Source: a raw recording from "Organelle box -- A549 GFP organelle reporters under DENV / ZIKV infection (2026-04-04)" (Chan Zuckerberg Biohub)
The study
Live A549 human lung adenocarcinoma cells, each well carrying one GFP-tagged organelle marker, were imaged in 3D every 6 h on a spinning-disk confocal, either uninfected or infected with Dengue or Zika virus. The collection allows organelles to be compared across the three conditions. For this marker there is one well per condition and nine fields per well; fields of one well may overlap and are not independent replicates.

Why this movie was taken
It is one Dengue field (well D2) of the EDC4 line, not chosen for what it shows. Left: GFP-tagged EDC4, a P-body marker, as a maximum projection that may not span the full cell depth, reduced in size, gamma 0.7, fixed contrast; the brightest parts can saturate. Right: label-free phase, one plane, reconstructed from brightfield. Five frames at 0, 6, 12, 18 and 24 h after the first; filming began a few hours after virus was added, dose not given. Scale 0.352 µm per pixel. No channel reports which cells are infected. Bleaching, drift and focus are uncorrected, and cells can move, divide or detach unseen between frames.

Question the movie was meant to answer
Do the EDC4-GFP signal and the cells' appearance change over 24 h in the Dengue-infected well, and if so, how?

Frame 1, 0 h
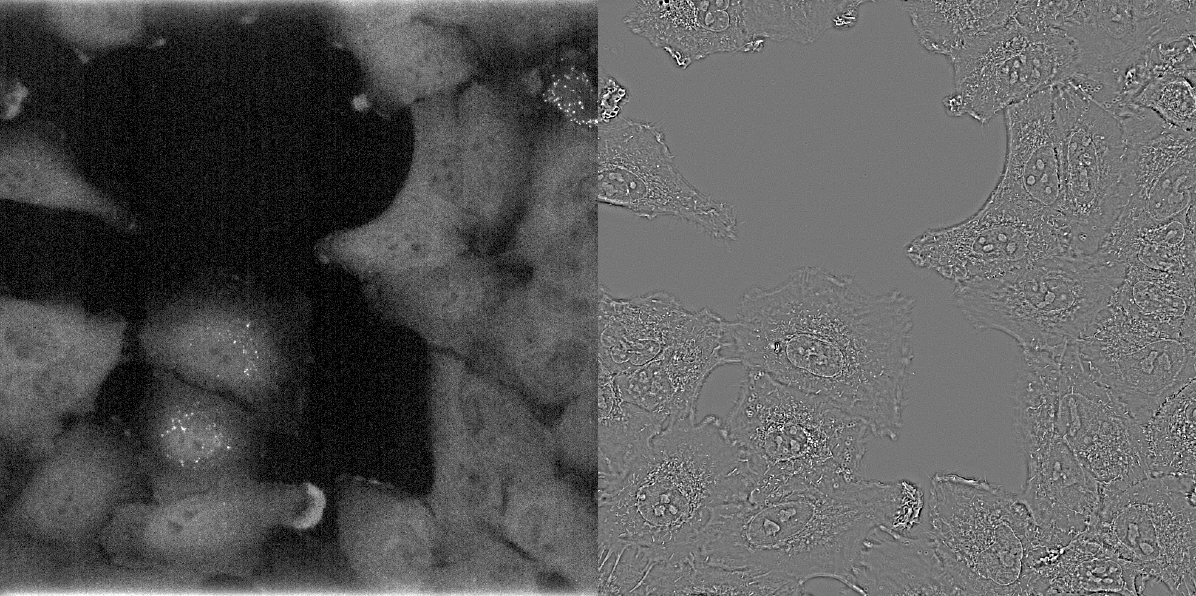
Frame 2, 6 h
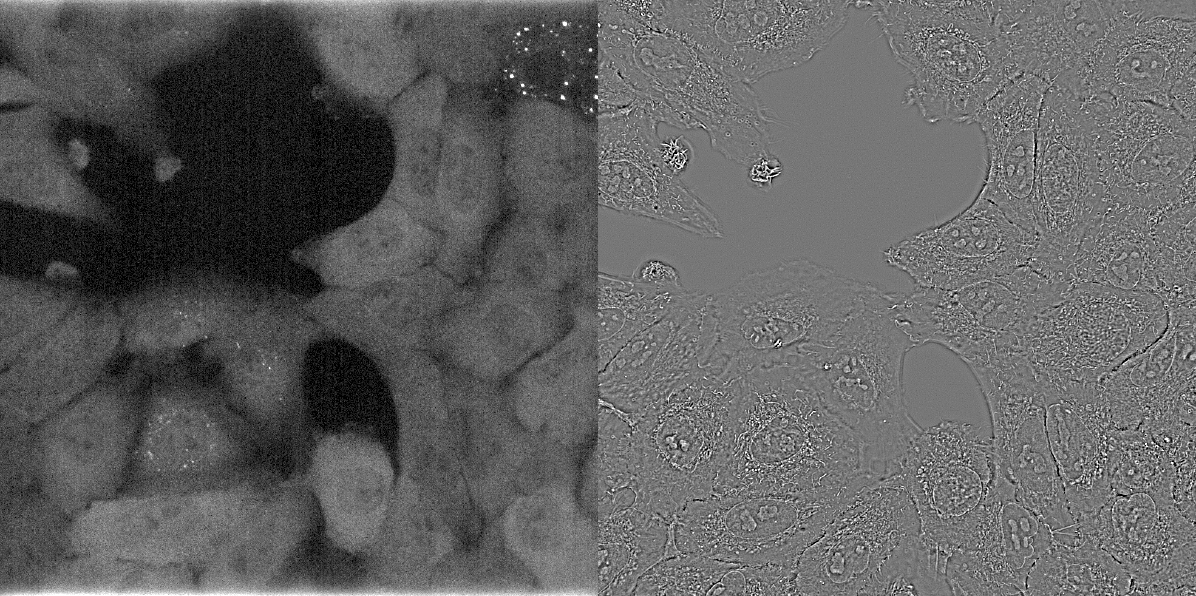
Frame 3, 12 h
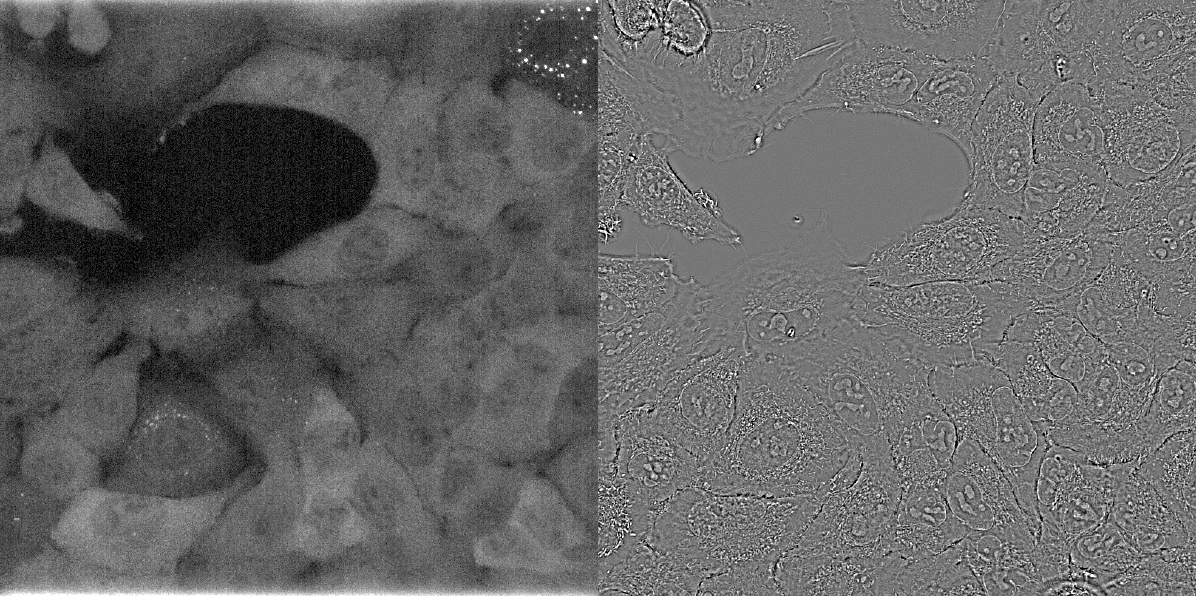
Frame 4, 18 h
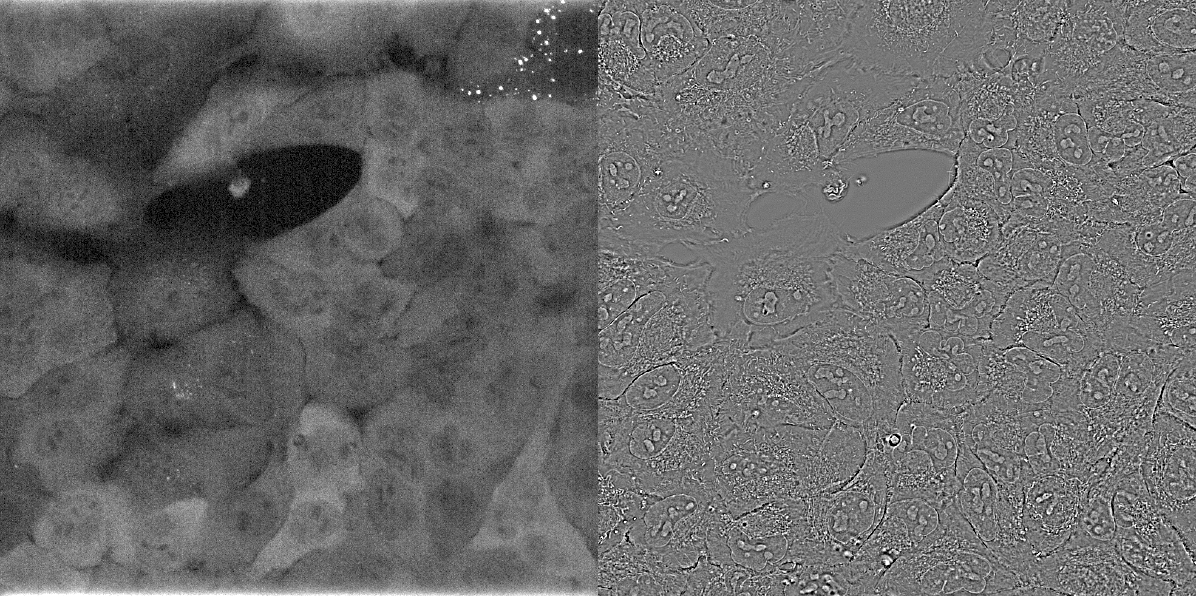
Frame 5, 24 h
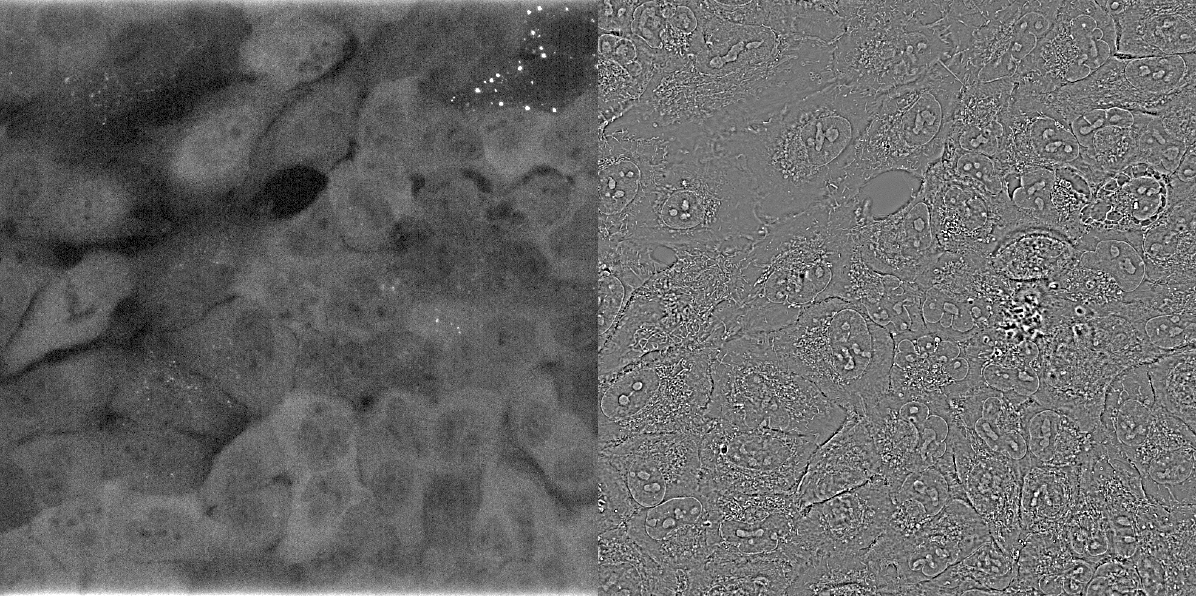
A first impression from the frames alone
There may be two classes of EDC4-channel puncta: large, scattered, lasting spots over weak haze, and fine perinuclear spots over ordinary haze. Seen: from 6 h the edge cells carry large, very bright, widely scattered spots over haze clearly weaker than their neighbours'. The spots last to 24 h, when two nuclei are involved, and they reach into the cell's tapered end. The central cells instead carry fine, dim spots close to the nucleus over ordinary haze, and these fade or change arrangement. Known: P-bodies are normally discrete cytoplasmic condensates, while autofluorescent lysosomes gather near the nucleus. Inference: perhaps only the edge cells express the tag strongly and most of the sheet is autofluorescent, so the EDC4 readout in this field may rest on one or two cells. A large condensed fraction that depletes the dilute pool is the alternative. Uninfected fields contain similar weak-haze punctate cells, so this is probably not viral.

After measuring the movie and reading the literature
Rare bright-spotted cells have the weakest haze
A very few cells, with or without added virus, carry lasting bright spots over the weakest green haze measured, nucleus included, but some spotless cells come close, so a mixed cell line is the likeliest explanation and not a proven one.

P-bodies are discrete cytoplasmic condensates, and EDC4 is one of their scaffold proteins. Most A549 cells in this Dengue-well field show an even green haze, but one cell or pair at the upper right shows lasting bright spots. The first reader proposed two classes of puncta.

First, what counts against a clean split. No test of identity can be run: there are no untagged cells, no second marker and no stated tagging method. And weak haze is not unique to the spotted cells: in uninfected_7, 6 of 14 nuclear readings of spotless cells are 0.133-0.145.

The contrast itself is real. The edge cell keeps 20-28 detected spots through all five frames, with 12-17 saturated from 6 h, while the central cells drop from 35 dim spots to 5. Two details need correcting. The edge spots are brighter more than larger: fitted widths overlap near the sampling limit. And at 0 h the edge cell, if it is the same one, is compact with fine spots around its nucleus, like the central cells.

The haze is weak as described. Readings over the nuclei of the two measured spotted cells or families are 0.095-0.121, roughly half the field median, and 0 of 85 ordinary nuclear readings in six fields fall that low. The margin to the lowest spotless nucleus is small, however, so this is the low end of a wide range rather than a proven separate class. Spotted cells number about three, in 2 of 6 fields, one of them uninfected. Virus is not needed.

Causes are inferred. Depletion of a dilute pool by the spots fits poorly, because missing haze is about 4-13 times the displayed spot signal and includes the nucleus; clipping makes that ratio an upper bound. Pure autofluorescence is possible but must be about half as strong in the spotted cells. The haze fills nuclei and a mitotic cell around its chromosomes, suggesting something soluble. I favour a mixed reporter line at about 45%, with autofluorescence, thickness and stray cells as live rivals.

The practical point survives most of these: in this field the bright, P-body-like signal comes from one or two cells, so field-average puncta counts would mostly report whether such a cell is in view. Whether the fine puncta are P-bodies cannot be told.

The nearest paper I opened shows P-bodies varying with the cell cycle, without memory across division; it does not describe this haze difference. Untagged A549 under the same settings, GFP with DDX6 staining, and genotyping by haze would decide.

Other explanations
1. Majority haze is essentially autofluorescence and only rare cells are detectably tagged (first reader; about 20%). For: haze varies from cell to cell without spots, so the rare cells could be at the low end. Against: the rare cells should share it, yet have about half the field median; haze fills nuclei, unusual for mitochondrial flavins (established knowledge).
2. Thickness or spreading (about 12%). For: the spotted cells are spread; haze fell as the edge cell apparently spread from 0 to 6 h; thin margins are as dim. Against: equally large nuclei in the same fields read 0.167-0.27; it does not explain the bright spots.
3. Stray cells of another tagged line or type (about 10%). LAMP1, PEX3 and PNPLA2 lines were in the experiment. Not excluded.
4. Condensation depletes a dilute EDC4 pool (about 7%). Against: missing haze summed over the cell is about 600-1660 units against 120-160 in displayed spots; clipped pixels would need to average 6-30 times the ceiling, while fitted peaks are mostly 0.5-5. The deficit includes the nucleus. Caveat: a projection does not measure mass, and the reference haze is the field's, which varies.
5. Dengue effect (under 2%): same cell type in the uninfected well.
Other or unresolved: about 4%. Fine perinuclear puncta may be autofluorescent lysosomes or small P-bodies; cannot tell.

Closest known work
PMC3534667 (opened, passages), the nearest: P-bodies in live U2OS GFP-Dcp1a cells vary with the cell cycle, disassemble in mitosis and reform, with no memory of number between mother and daughters. Same: cell-to-cell variation in puncta. What is left as new: only that the few bright-spotted cells of this EDC4-GFP A549 line also have the weakest diffuse haze.
PMC9987799 (opened, passages): EDC4 interactions and P-body-like dots in fixed, transfected HEp-2 cells; the passages read do not address mosaicism or haze.
PMC4430274 (not opened, abstract): EDC4 and Dcp1a assembly in macrophages.
PMC7373430 (not opened, abstract): concentrations of yeast P-body proteins, relevant to the depletion rival.
Searches on knock-in mosaicism and silencing returned nothing matching.

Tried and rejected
Separating by spot width: overlaps, although the fit works on simulations. By distance from the nucleus: fails at 0 h. By haze alone: an unselected search for low-haze areas in all 6 fields finds many spotless ones, mostly thin margins or gaps, but also nucleated spotless cells in uninfected_7. My first statement that the haze is half that of every other cell measured is withdrawn. Summed fitted intensities: dominated by bad wide fits in some frames; clipped sums used instead. Bright debris in DENV_1 at 24 h looks like dead material in phase.
Could processing make it? The maximum projection adds out-of-focus haze and depends on thickness; gamma and clipping exaggerate apparent spot size; the bright band at the top border raises haze over about 25 rows, so it cannot create weak haze. None of these would give bright spots in one cell only. Nuclei were placed by hand, which could bias the minimum.

